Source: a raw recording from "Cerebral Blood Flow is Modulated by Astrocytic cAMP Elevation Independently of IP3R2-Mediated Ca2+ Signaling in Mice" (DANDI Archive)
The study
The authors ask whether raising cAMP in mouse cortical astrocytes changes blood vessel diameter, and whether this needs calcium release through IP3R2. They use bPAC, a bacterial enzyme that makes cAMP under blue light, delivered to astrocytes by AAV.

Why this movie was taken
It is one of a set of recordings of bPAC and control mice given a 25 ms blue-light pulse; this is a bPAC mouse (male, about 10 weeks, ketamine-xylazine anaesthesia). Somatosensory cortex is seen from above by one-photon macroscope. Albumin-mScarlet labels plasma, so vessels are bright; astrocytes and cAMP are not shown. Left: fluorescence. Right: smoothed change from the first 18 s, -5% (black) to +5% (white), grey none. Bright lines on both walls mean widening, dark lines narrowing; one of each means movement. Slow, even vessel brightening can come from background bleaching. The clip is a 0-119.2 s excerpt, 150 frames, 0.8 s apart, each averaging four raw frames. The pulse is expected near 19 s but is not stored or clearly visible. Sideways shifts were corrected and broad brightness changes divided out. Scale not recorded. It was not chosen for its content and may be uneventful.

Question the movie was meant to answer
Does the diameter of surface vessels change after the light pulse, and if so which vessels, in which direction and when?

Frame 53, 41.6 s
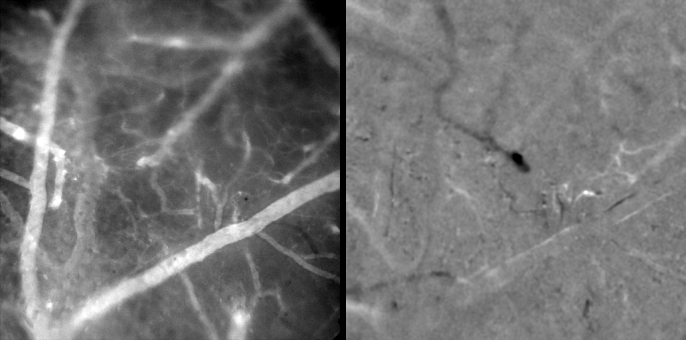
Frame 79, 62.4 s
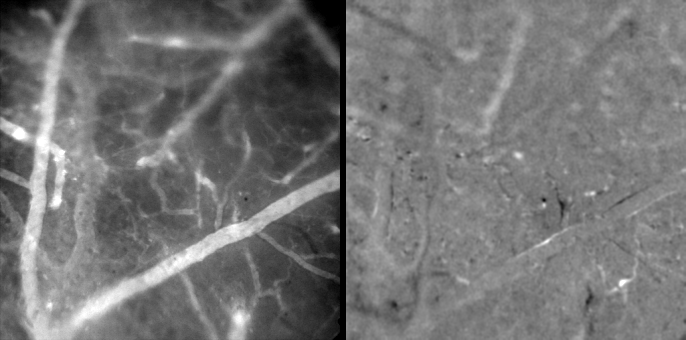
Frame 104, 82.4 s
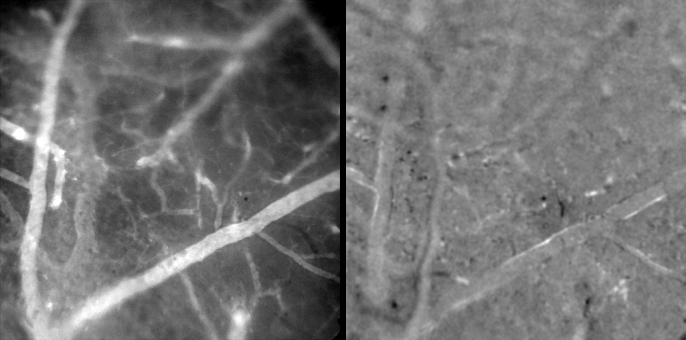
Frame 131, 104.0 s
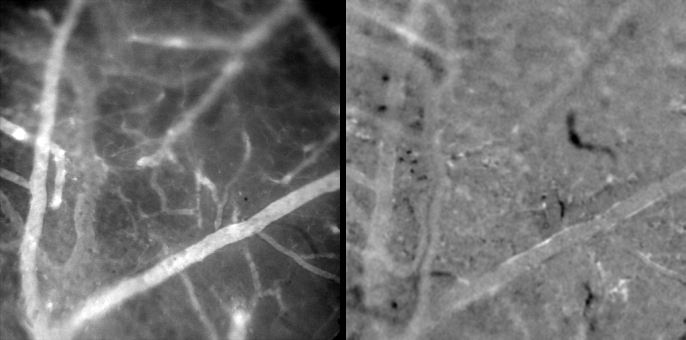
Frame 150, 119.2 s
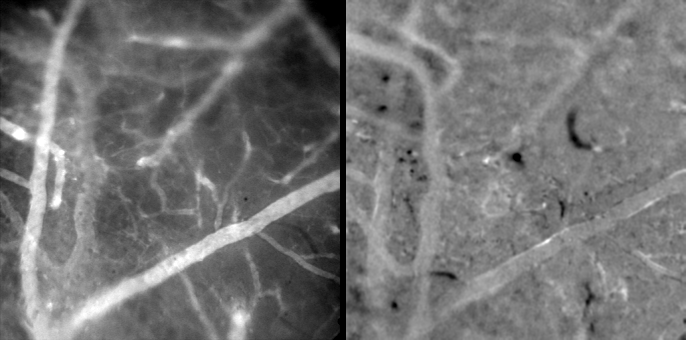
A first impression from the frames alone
Unmixed side-by-side blood streams may explain the two- and three-line patterns in the winding vessel. Seen: at 27.2 and 77.6 s plasma-rich signal continues from the side branch round the V into the half of the winding vessel nearer the first trunk, while the other half stays darker and lines up with the lower continuation. At 68.0 and 71.2 s the near side is dark and the far side bright, the bright strip continuing into the lower continuation. At 101.6-104.0 and 115.2 s there are three stripes, with a dark one between two brighter ones, and a thin dark cross branch reaches the junction at 101.6 and 115.2 s. Established: converging laminar streams in small vessels can stay unmixed for long distances. Inference: the stripes may be inflows of different red-cell content travelling in one vessel, which would favour venous convergence. This differs from my notes, which assigned one line to a separate companion vessel. Either way, the pattern can imitate paired wall lines and mislead a diameter measurement.

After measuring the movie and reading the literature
Two blood streams share one brain vessel unmixed
In one mouse, where small brain-surface vessels join, the blood from each appears to stay on its own side of the joint vessel for some distance, which together with a separate neighbouring strip makes line patterns that could be mistaken for a change in vessel width.

Blood in small vessels is not turbulent, so two streams that meet can run side by side. The first reader proposed this for a dim winding vessel. The two-stream core holds in this mouse; the third line and cross branch do not fit, and neither depth nor a second mouse could settle the matter.

The vessel receives a V-shaped side branch and a lower continuation, whose brightness flickers almost independently (r 0.17). The half nearer the first trunk carries the side branch's flicker along with the lower one's; the far half carries almost only the lower one's (0.84 vs 0.14). The difference between halves follows the side branch at 0.63, 0.61 and 0.58 over about 125 pixels (null maxima 0.25-0.28). The lower branch's opposite effect is weaker (0.29-0.25) and lacks the expected delay. An unrelated inflow gives nothing, and the plain fluorescence panel agrees, so smoothing did not make the pattern.

Along the vessel's middle, the lower branch's signal arrives later with distance, up to 0.34 s. This increase appears in four frequency bands, though their sizes differ. It suggests flow from branches into trunk, as in a vein, but the delays are shorter than one averaged frame.

Of six confluences chosen by eye, the side tributary keeps its own side at four, all in this mouse: two here and two in another field. Both named inflows form significant opposite lanes at only two. One junction in another mouse is inconsistent and one contradicts the pattern. The claim is therefore limited to one animal.

The third line has another source. At 68.0 and 71.2 s the lower branch and the vessel's middle are dark while the far line is bright. It follows a strip beside the lower branch (partial r 0.78), not the branch (-0.23), and brightens slowly. Clear bright-dark-bright occurs in 4 of 150 frames. The earlier companion-vessel note was right for this line. The cross branch adds nothing detectable.

One lumen is inferred: the flickering width does not grow after the junction, but lanes 3 pixels apart are blurred to 8-11, and two lumens remain possible (about 15%). Red-cell content as the contrast, and error in a diameter readout, are untested.

Unmixed converging red-cell streams are described in microchannels (PMC6941945), and one-sided red-cell content after convergence in simulations (PMC6503071). The source paper was not readable; its record does not mention it. What is left is a living-brain case in which natural flicker traces each tributary.

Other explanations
(1) Two lumens together or at two depths, about 15%. For: same lanes expected; V appears slower than low (about 0.18 vs 0.10 s over 75 px). Against: no widening, similar lanes at other junctions of this mouse. Off-axis slower flow fits one lumen too. Lanes are 3 px apart and 8-11 px wide, so width is weak evidence.
(2) Diverging arterial flow with a skewed parent profile, about 4%. Against: delay direction. For: delays are sub-frame, differ between bands, and the near-far difference shows no delay for low.
(3) Sideways motion or movement correction, under 2%: would not make each half follow a different upstream branch.
(4) Diameter change, under 2% for the fast lanes; slow wall drift may contribute to the far strip.
(5) Processing artefact (averaging, smoothing, brightness division, excerpt), under 2%. Broad division cannot place a branch's private flicker on one side of another vessel; the less processed left panel agrees. Four-frame averaging and blur would hide lanes rather than make them, but averaging could distort delays. Blur from the V branch itself is plausible only next to the junction, not 85-125 px away.
(6) All three stripes plus cross branch as streams of one lumen (the wider first claim), about 5%: contradicted by checks.

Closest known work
Nearest: PMC6941945 (opened, passages): microfluidic network where a bimodal red-cell profile is attributed to lack of mixing of converging red-cell fluxes. Same: unmixed inflows after a confluence. Left as new here: living mouse brain, through bone, with each tributary's own spontaneous flicker as the tracer, and a possible confound of diameter movies; no new physics.
PMC6503071 (opened, passages): 3D simulation, one side of a capillary convergence carries more red cells because one feeder supplies more. In silico.
PMC4735796 (opened, passages): 2D simulation of converging vessels; cell-free region at the confluence tip. No tracing of inflows.
PMC4465795 (opened, passages): rat retinal velocity profiles; no unmixed streams in passages read.
PMC5643486 (opened, passages): cortical fluorescein angiography; no laminar-stream result in passages read.
PMC10487464 (opened, passages): same labelling, no streams in passages read.
General knowledge, not tested here: laminar venous filling in fluorescein angiography is textbook.

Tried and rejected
Cross branch as a third inflow: no added signal; the part to its left is not positively correlated with it (-0.14 to -0.29). Far strip as low inflow: rejected. Junctions in other mice: inconsistent or against. First fixed-lag test at rec_16129970 right lost the lane downstream, but that used a negative lag; searching lags within the null gave 0.49 and 0.32 with positive lags, a change made after seeing the first result. Lag of rec_16129970 left main inflow is negative (-0.4, -0.2 s), against a simple delay. Lag-fitted regression puts the V peak at W 0 to 1 above s 112, although the near-far test still finds V opposite the right branch there (-0.40, -0.42); persistence past that junction is therefore unsettled. 'up2' delay ambiguous (-0.98 s). A diagonal-vein reference was badly placed and not used. No link to the light pulse is claimed.

